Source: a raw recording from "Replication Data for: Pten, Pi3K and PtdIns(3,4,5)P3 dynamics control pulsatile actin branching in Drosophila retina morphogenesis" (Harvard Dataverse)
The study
The authors film living Drosophila retinas (pupal, inferred; exact age not recorded) by confocal microscopy. They compare wild-type eyes with pten3, Pi3K21B and Rac1 Rac2 mutant eyes, Rac1 overexpression and Pi3K-CAAX clones, using reporters of junctions, F-actin, myosin II, Abi, PIP3, Rac1, Pi3K and Pten. Pi3K makes the lipid PIP3 and Pten removes it. In general, each ommatidium shows four cone cells inside two primary pigment cells, surrounded by lattice cells and bristles.

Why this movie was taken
It is one of several GFP-tagged Rac1 recordings in pten3 mutant (EGUF method) and wild-type eyes, collected for comparison; it was not chosen for a particular event. Single panel, ommatidia face-on; grey is GFP-tagged Rac1. 65 frames about 60 s apart, 0 to 64.0 min; stated scale 0.106 µm per pixel (unclear whether before or after downscaling). No stimulus is recorded. Stacks were z-aligned, Gaussian-smoothed and projected, so depth is lost; display contrast is fixed (gamma 0.8). Brightness is not comparable between movies. The eye is curved and the imaged slab thin, so dark edges, changes in visible area and fading can reflect focus drift or bleaching; sudden whole-field jumps are probably movement.

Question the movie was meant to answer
Where is Rac1 in the cells of a pten3 mutant retina, and does its level or distribution change over about an hour?

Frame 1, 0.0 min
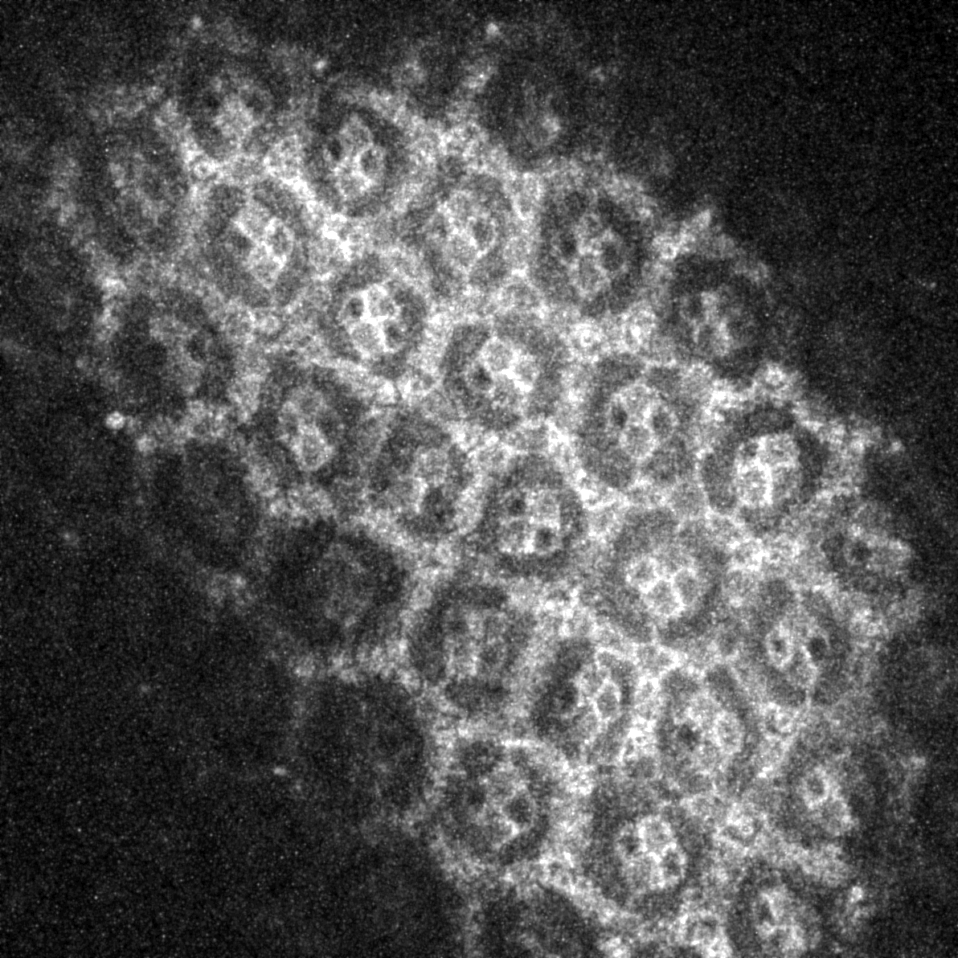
The pupal eye epithelium tiles itself into ommatidia: four cone cells meet at the centre, two primary pigment cells wrap them, and lattice cells and bristle groups fill the spaces between neighbours. Their shared contacts are kept in shape by a balance between myosin II, which shortens junctions, and branched actin, which pushes them out again. Rac1 is a small GTPase that, in its GTP-bound form, drives this branched actin through the Abi-containing WAVE complex and Arp2/3. In other cells PIP3 helps recruit Rac activators, so losing Pten, which removes PIP3, could alter where or when Rac1 acts. The GFP tag reports total Rac1, not its active fraction.

At the start, Rac1 is unevenly shared among cell types. It is concentrated along cone cell contacts, forming crosses and small loops around darker cell interiors, and is abundant in the lattice cells, where a broad, grainy signal suggests cytoplasmic or vesicular pools as well as membrane. The primary pigment cells stand out as darker rings with little Rac1. Cone cell groups differ in pattern and intensity between ommatidia, which could be real variation or different depths in the curved eye; the dim outer ommatidia probably lie partly outside the imaged slab. One frame cannot show dynamics.

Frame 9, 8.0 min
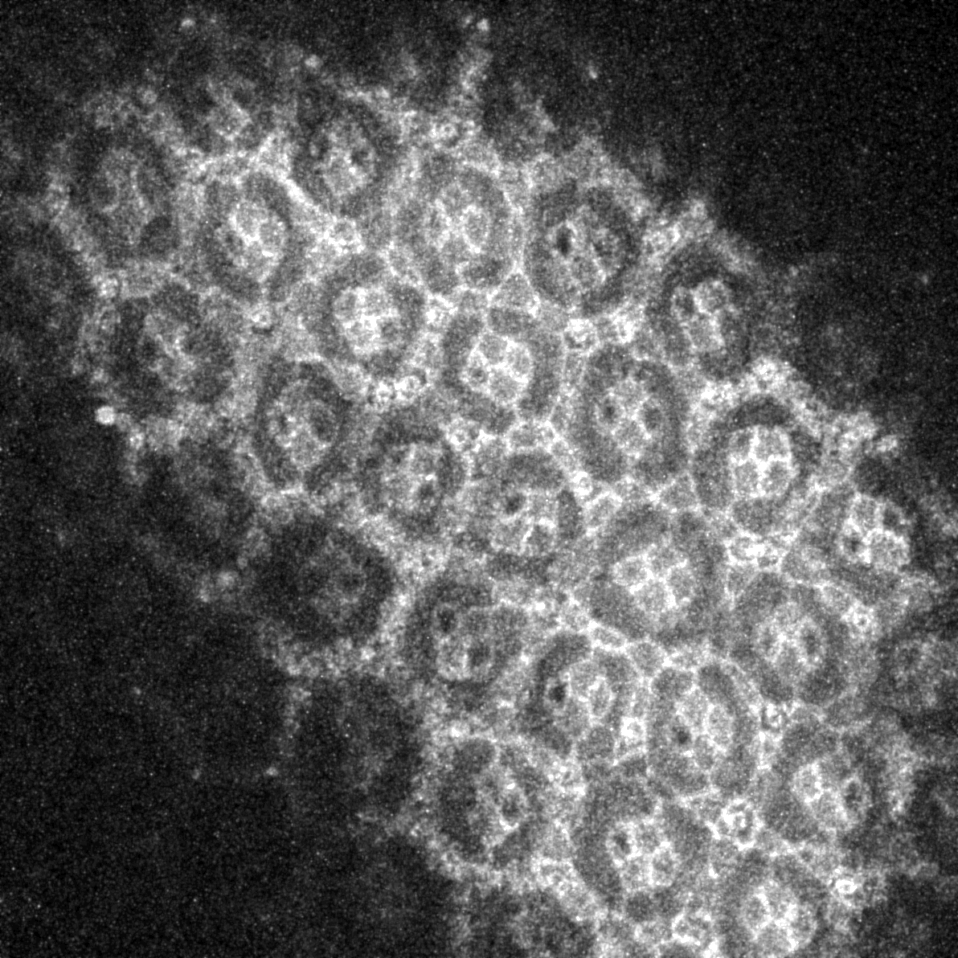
The ommatidia keep their arrangement over these eight minutes, and Rac1 keeps its bias toward cone and lattice cells, with the primary pigment cells still comparatively poor in it. What changes is how clearly Rac1 outlines the cells. Among the lattice cells, the grainy signal gradually resolves into thin lines along cell borders and small rings in the bristle groups, so a sizeable share of Rac1 there probably sits at or near membranes, as expected for a lipid-anchored GTPase.

Recruitment to junctions could sharpen these borders, but a shift of the imaged slab toward them is more likely: central cone cells gain only about 10%, whereas ommatidia along one margin, dim at first, come into view with distinct cone cells, one of them nearly doubling in signal.

Within each central cone quartet the four cells keep the same contacts, and Rac1 keeps marking them; the crosses and loops that seem to alternate from frame to frame are that one pattern under noise. The dark Rac1-poor spots are also lasting. They sit in the two opposed cone cells that the short central contact holds apart, by the known geometry of the quartet probably the anterior and posterior cells [PMC8180261].

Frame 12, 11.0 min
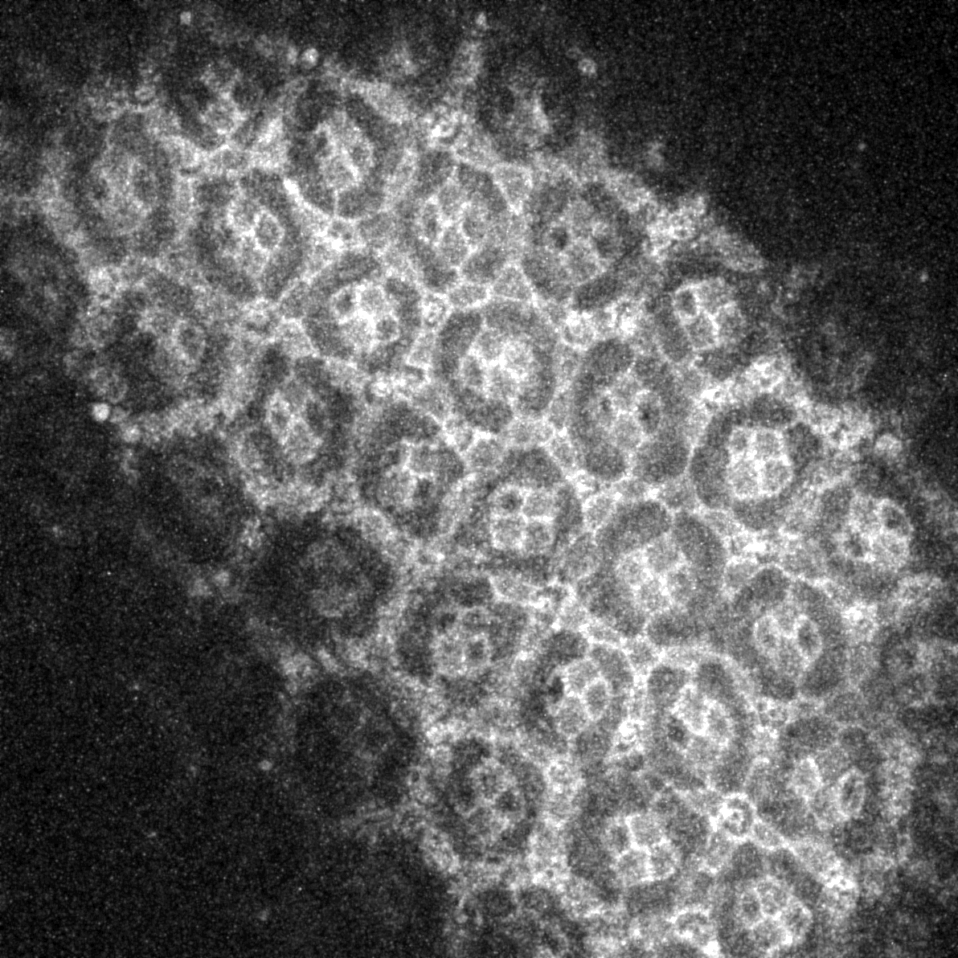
Rac1 stays biased toward cone and lattice cells, and its pattern becomes easier to assign to particular membranes. Lattice cells now show Rac1-rich edges around paler, often triangular interiors. The primary pigment cells remain Rac1-poor inside, but in several ommatidia a thin Rac1 line crosses the dark ring where the two cells meet, so their membranes are not devoid of it. Because this sharpening is widespread and cone cells along the upper margin also become clearer, further slab movement explains it better than a tissue-wide rise in Rac1.

One narrow lattice contact between two ommatidia stays strongly Rac1-rich in every frame, its signal concentrating toward one end. This could be local enrichment, perhaps accompanying actin assembly, or closely apposed membranes; total Rac1 cannot show activation.

The cone quartets hold still at this time scale: the same Rac1-marked contacts are present in each frame, differing only in how clearly the noise lets them show. The Rac1-poor spots likewise stay in place, again in one opposed pair of cone cells, which suggests stable Rac1-excluding compartments rather than passing vesicles.

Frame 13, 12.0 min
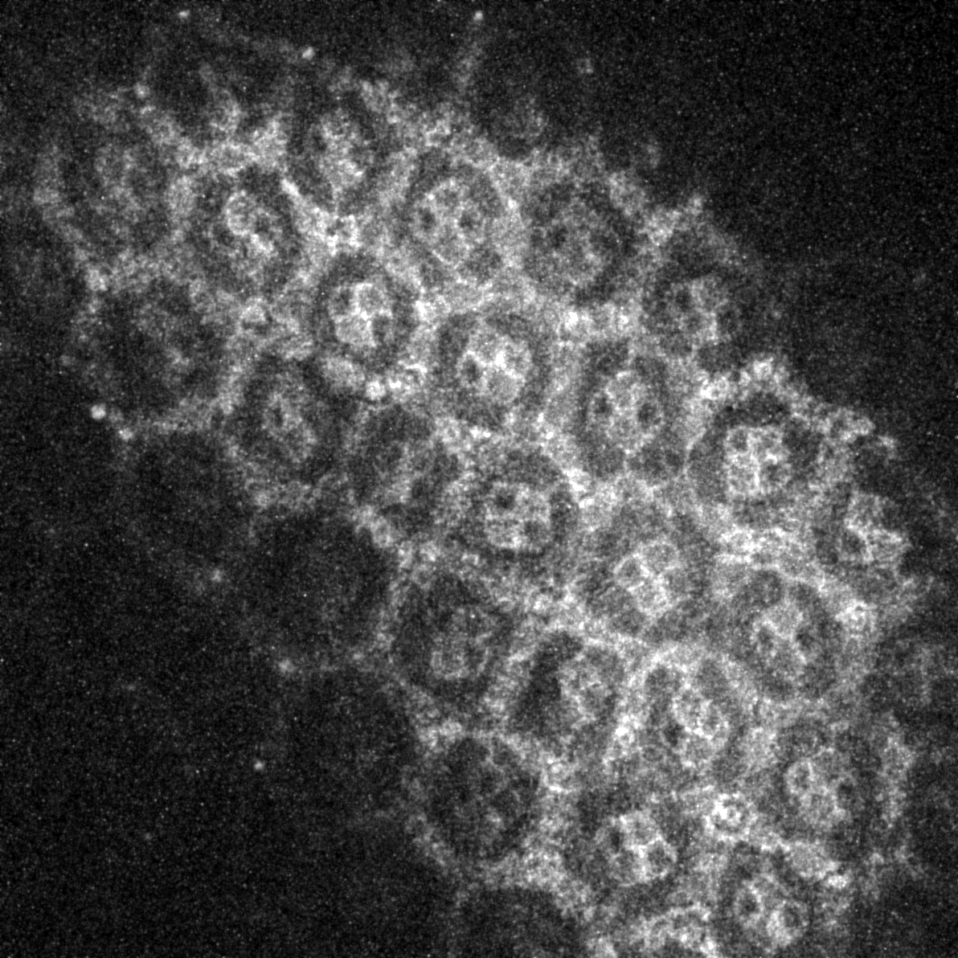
Rac1 has probably not been lost or moved within cells over this minute; instead, the imaged slab has shifted relative to the retina. Ommatidia along both long margins dim together, several cone groups there almost vanish, and the fine Rac1 outlines of lattice cells and bristle groups dissolve into the grainy signal seen at the start. Bleaching or coordinated Rac1 release would not readily produce such an abrupt, edge-weighted loss while central cone groups keep their crosses.

The reversal supports depth as the cause of the earlier sharpening. It also suggests that Rac1 in lattice cells is layered: border-associated at one level, and more diffuse, vesicular or spread over the cell face at another. The shrinking visible area of a domed eye fits a slab moving outward, toward the apical surface, but that is a guess.

The narrow Rac1-rich lattice contact survives the shift, still strongest at one end, so its enrichment probably spans some depth. Primary pigment cells remain comparatively Rac1-poor.

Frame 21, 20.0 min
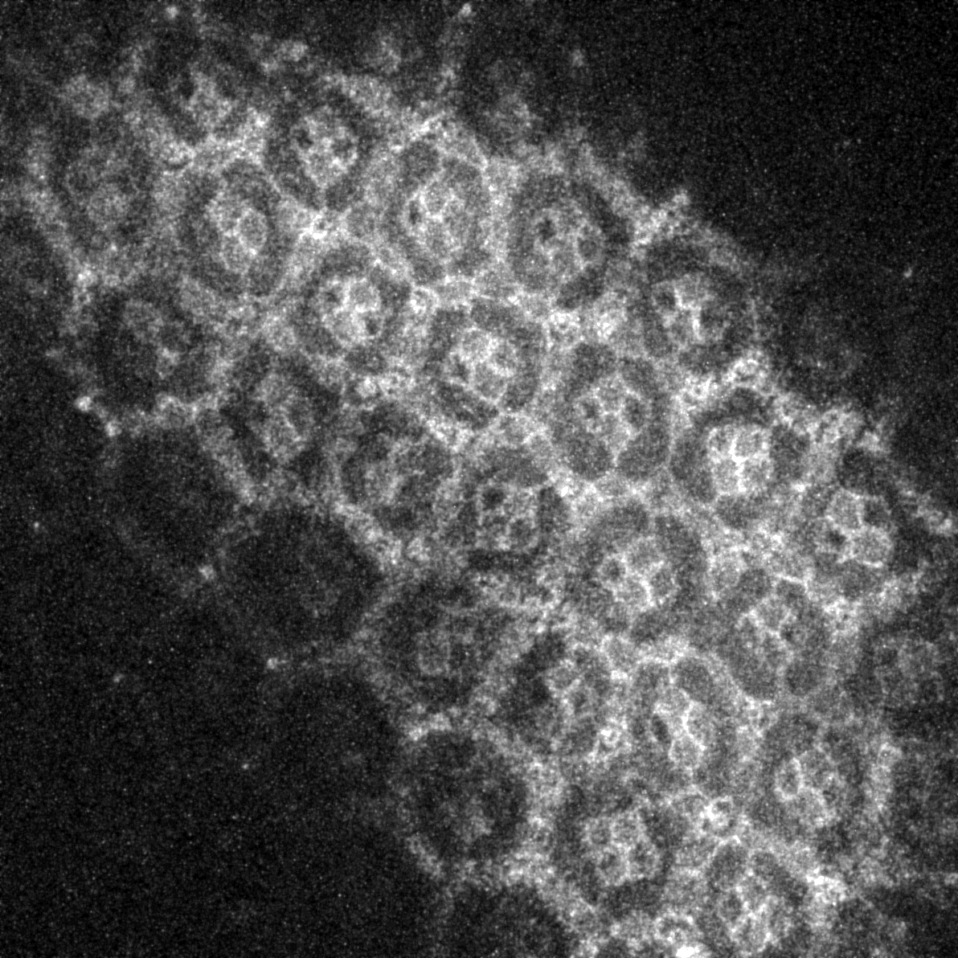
Rac1 keeps the same distribution between cell types over these eight minutes, while its signal partly recovers from the drop at 12 min. Central cone, pigment and lattice cells rise together by only a few per cent and stay about 15% below their 11 min level. Cone groups along the upper margin regain clear four-cell outlines, some gaining 30-40%, while those along the opposite margin stay dim, so tilt or uneven slab movement explains this better than tissue-wide recruitment.

The lattice signal gradually sharpens from grainy patches back into thin borders outlining the primary pigment cells, and fine Rac1 lines again mark several contacts between the two pigment cells of a pair. The reappearance of borders weakens any case that Rac1 had left the membrane at 12 min.

Cone-cell contacts look rougher in single frames now that the signal is weaker, but each quartet keeps the contact pattern it had before the drop, and the Rac1-poor spots remain in the same opposed cone cells. Neither the contacts nor the compartments were rearranged by whatever dimmed the tissue.

The narrow lattice contact no longer stands out as a sharp line, so its enrichment may be less durable or more depth-dependent than I suggested.

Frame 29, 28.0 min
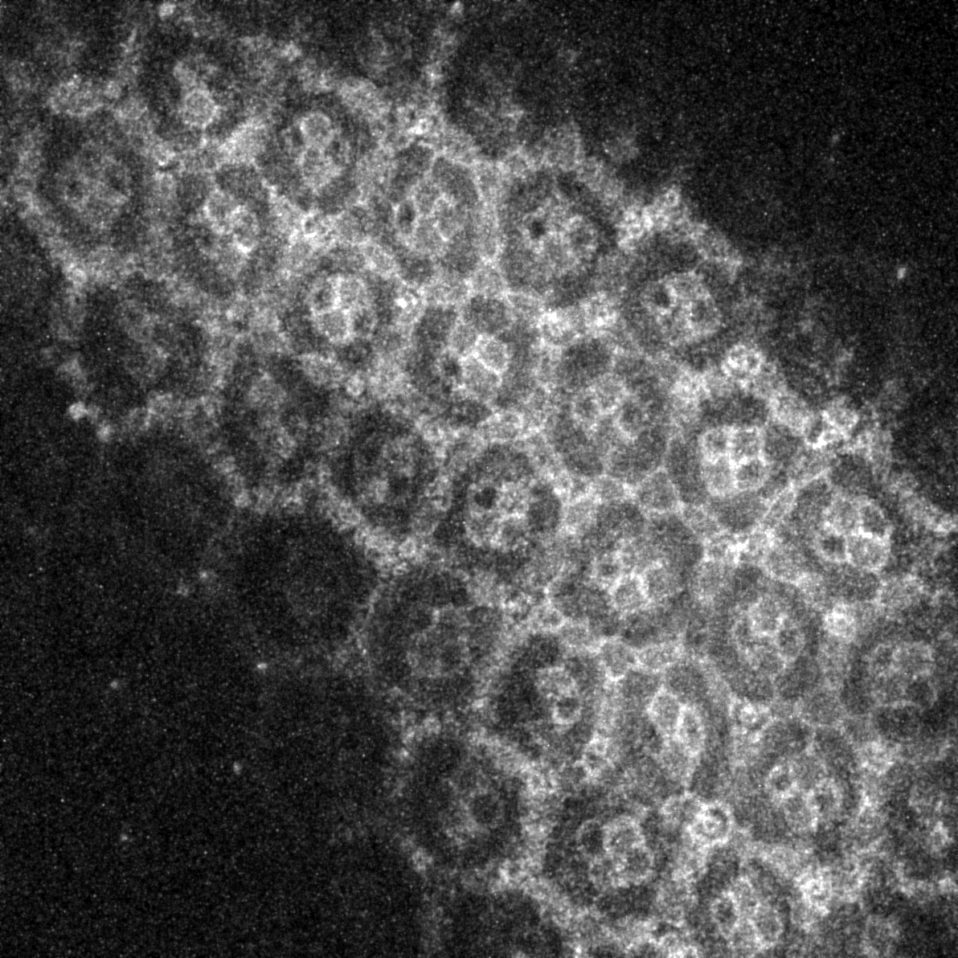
Rac1 keeps its cell-type bias through these eight minutes, and the tissue as a whole dims only slightly, by about 5% in the central cone, pigment and lattice cells. The primary pigment cells remain Rac1-poor between richer cone and lattice cells, so this steady difference is better supported than any slow redistribution. Some cone groups along the lower-left fade while others, including one at the right margin, become clearer, which fits uneven depth changes more readily than coordinated recruitment.

The bristle groups give a steadier pattern. In one near the lower edge, Rac1 keeps forming a compact ring around a darker interior, consistent with membrane-associated Rac1 in tightly wrapped cells, although stacked membranes would add to the signal.

Dark compartments in the cone groups are persistent. One in the upper row remains, and another lower in the eye, occupying much of one cone cell, stays in place throughout even when its rim is hard to see in a single frame. Both belong to the opposed pair of cone cells held apart by the central contact, so these look like lasting features of particular cells rather than vacuoles that come and go.

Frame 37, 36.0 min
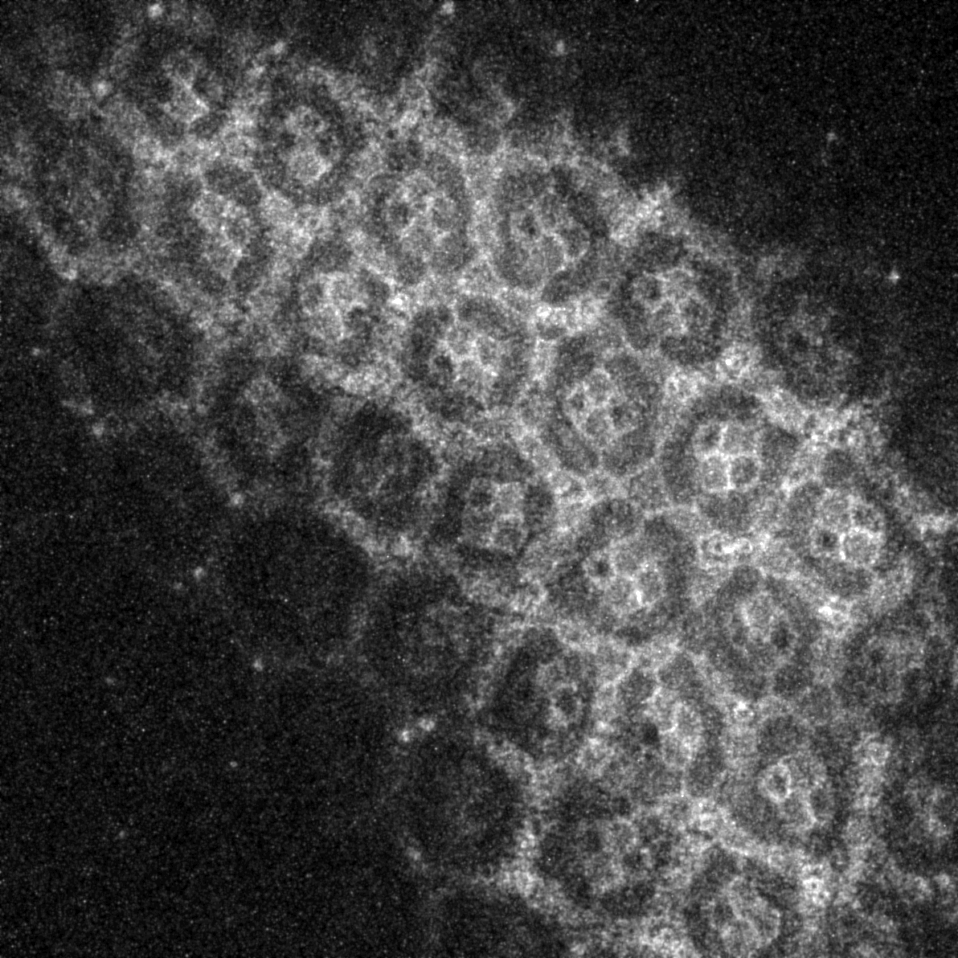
Rac1 keeps its ranking between cell types over these eight minutes, but all of them dim: central cone and primary pigment cells lose about 12% of their signal and lattice cells about 8%. A fade shared by every cell type points to bleaching or a shift in depth before any loss of Rac1. It is also uneven. Ommatidia along the lower-left margin lose much more and their cone groups become nearly unreadable, whereas one at the opposite margin grows clearer; bleaching should not favour one side, so slab tilt or movement probably adds to it. Lattice borders soften again, as at 12 min but more slowly.

Cone-cell contacts hold their pattern through the fade. In a group toward the right margin the four-cell cross stays recognisable in every frame, and in the more central groups the contacts lose contrast without changing arrangement, so Rac1 is probably maintained along them even if individual molecules exchange.

Two dark compartments in upper cone groups persist, but the lower bristle ring I called steady loses its outline after about 32 min, so it too may depend on depth.

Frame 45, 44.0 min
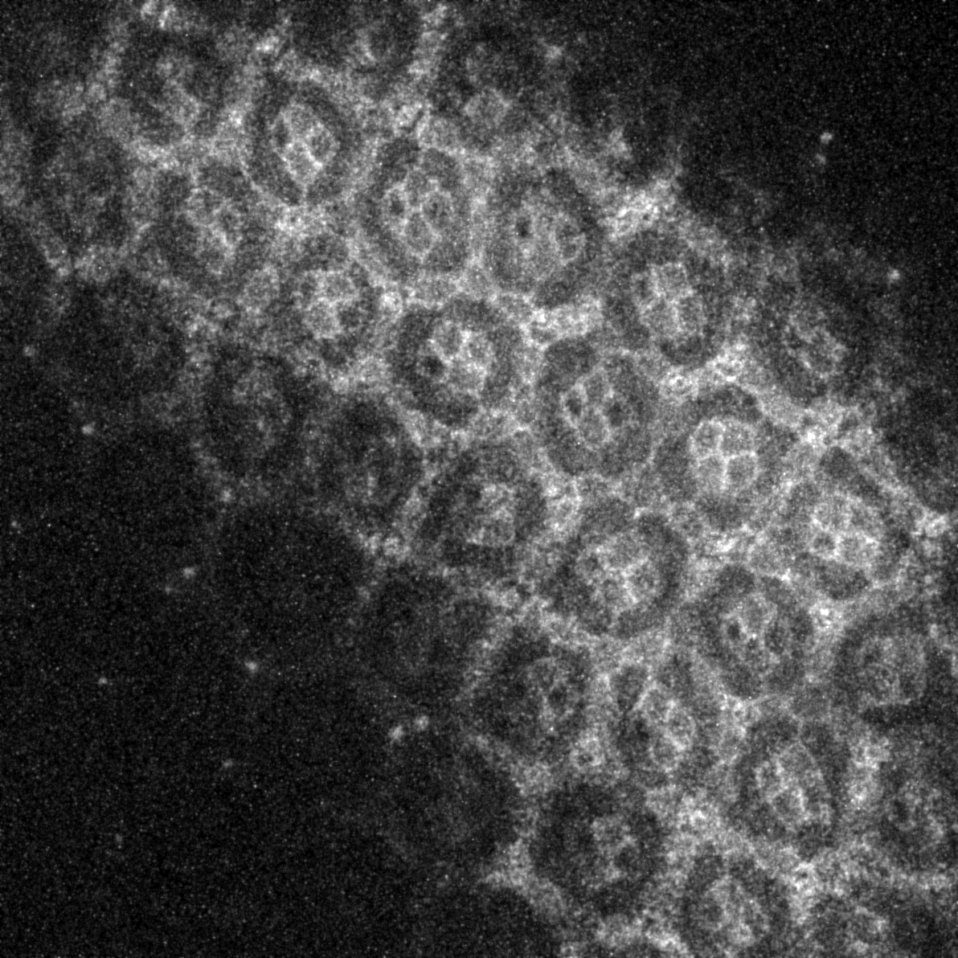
Rac1 stays divided as before, rich in cone and lattice cells and poor in primary pigment cells, and the fade slows: central cells of all types lose only a few per cent. The lower-left ommatidia dim further while some along the upper margin become clearer, one by about a quarter, which again fits tilt or movement of the slab rather than recruitment.

Cone-cell contacts change in clarity, not in arrangement. One group toward the right keeps its four-cell cross throughout. An upper-left group shows a distinct Y-shaped contact from about 40–41 min as the whole group brightens, so this is a contact coming into view rather than a new one. In a lower-right group, the bright loop around one cone cell looks broken in some frames but keeps its place. Such stability suits cone quartets, whose neighbour exchange takes about 10 h in other work [PMC8180261], and shows no tissue-wide Rac1 pulse.

The Rac1-poor compartments stay put as well: one in an upper cone group persists clearly, and others in lower groups lose contrast in single frames without leaving their cells.

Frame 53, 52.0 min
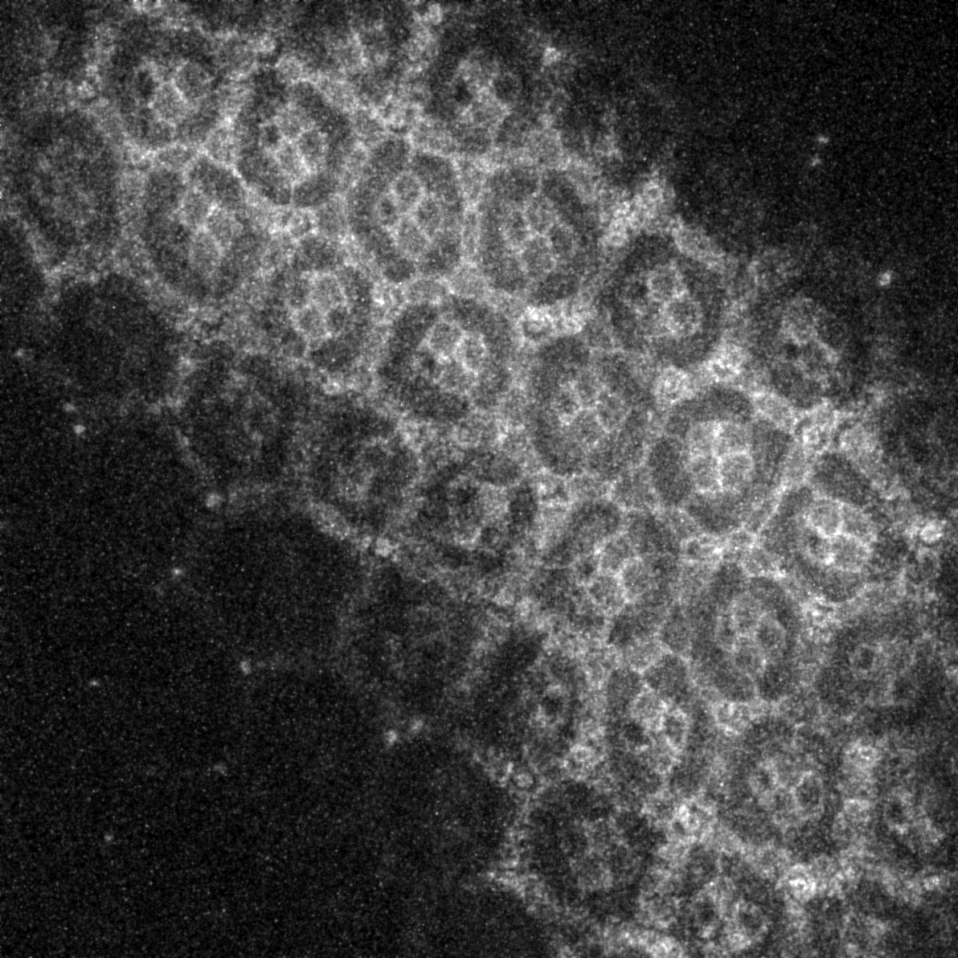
Rac1 keeps its division between cell types, rich in cone and lattice cells and poor in primary pigment cells, and its level holds nearly level in the central cells over these eight minutes. Lattice Rac1 again resolves into thin borders around the pigment cells, and short Rac1 lines mark some contacts between paired pigment cells. Upper-left cone groups sharpen while the lower-left margin stays dim, so a further uneven depth shift is likelier than recruitment.

The right-hand cone group keeps its Rac1-rich cross, and its neighbours keep their own contact patterns, extending the evidence for a maintained contact pool. The Rac1-poor spots stay in their opposed cone cells too. In the upper group with the long-lasting spot, the spot loses contrast around 49–52 min while cone outlines emerge, yet it is still darker than the cells beside it; a small depth change would do this without any change in the compartment.

In a bristle group between upper ommatidia, Rac1 repeatedly outlines a small dark interior from 47 min, probably at the membranes of tightly wrapped cells.

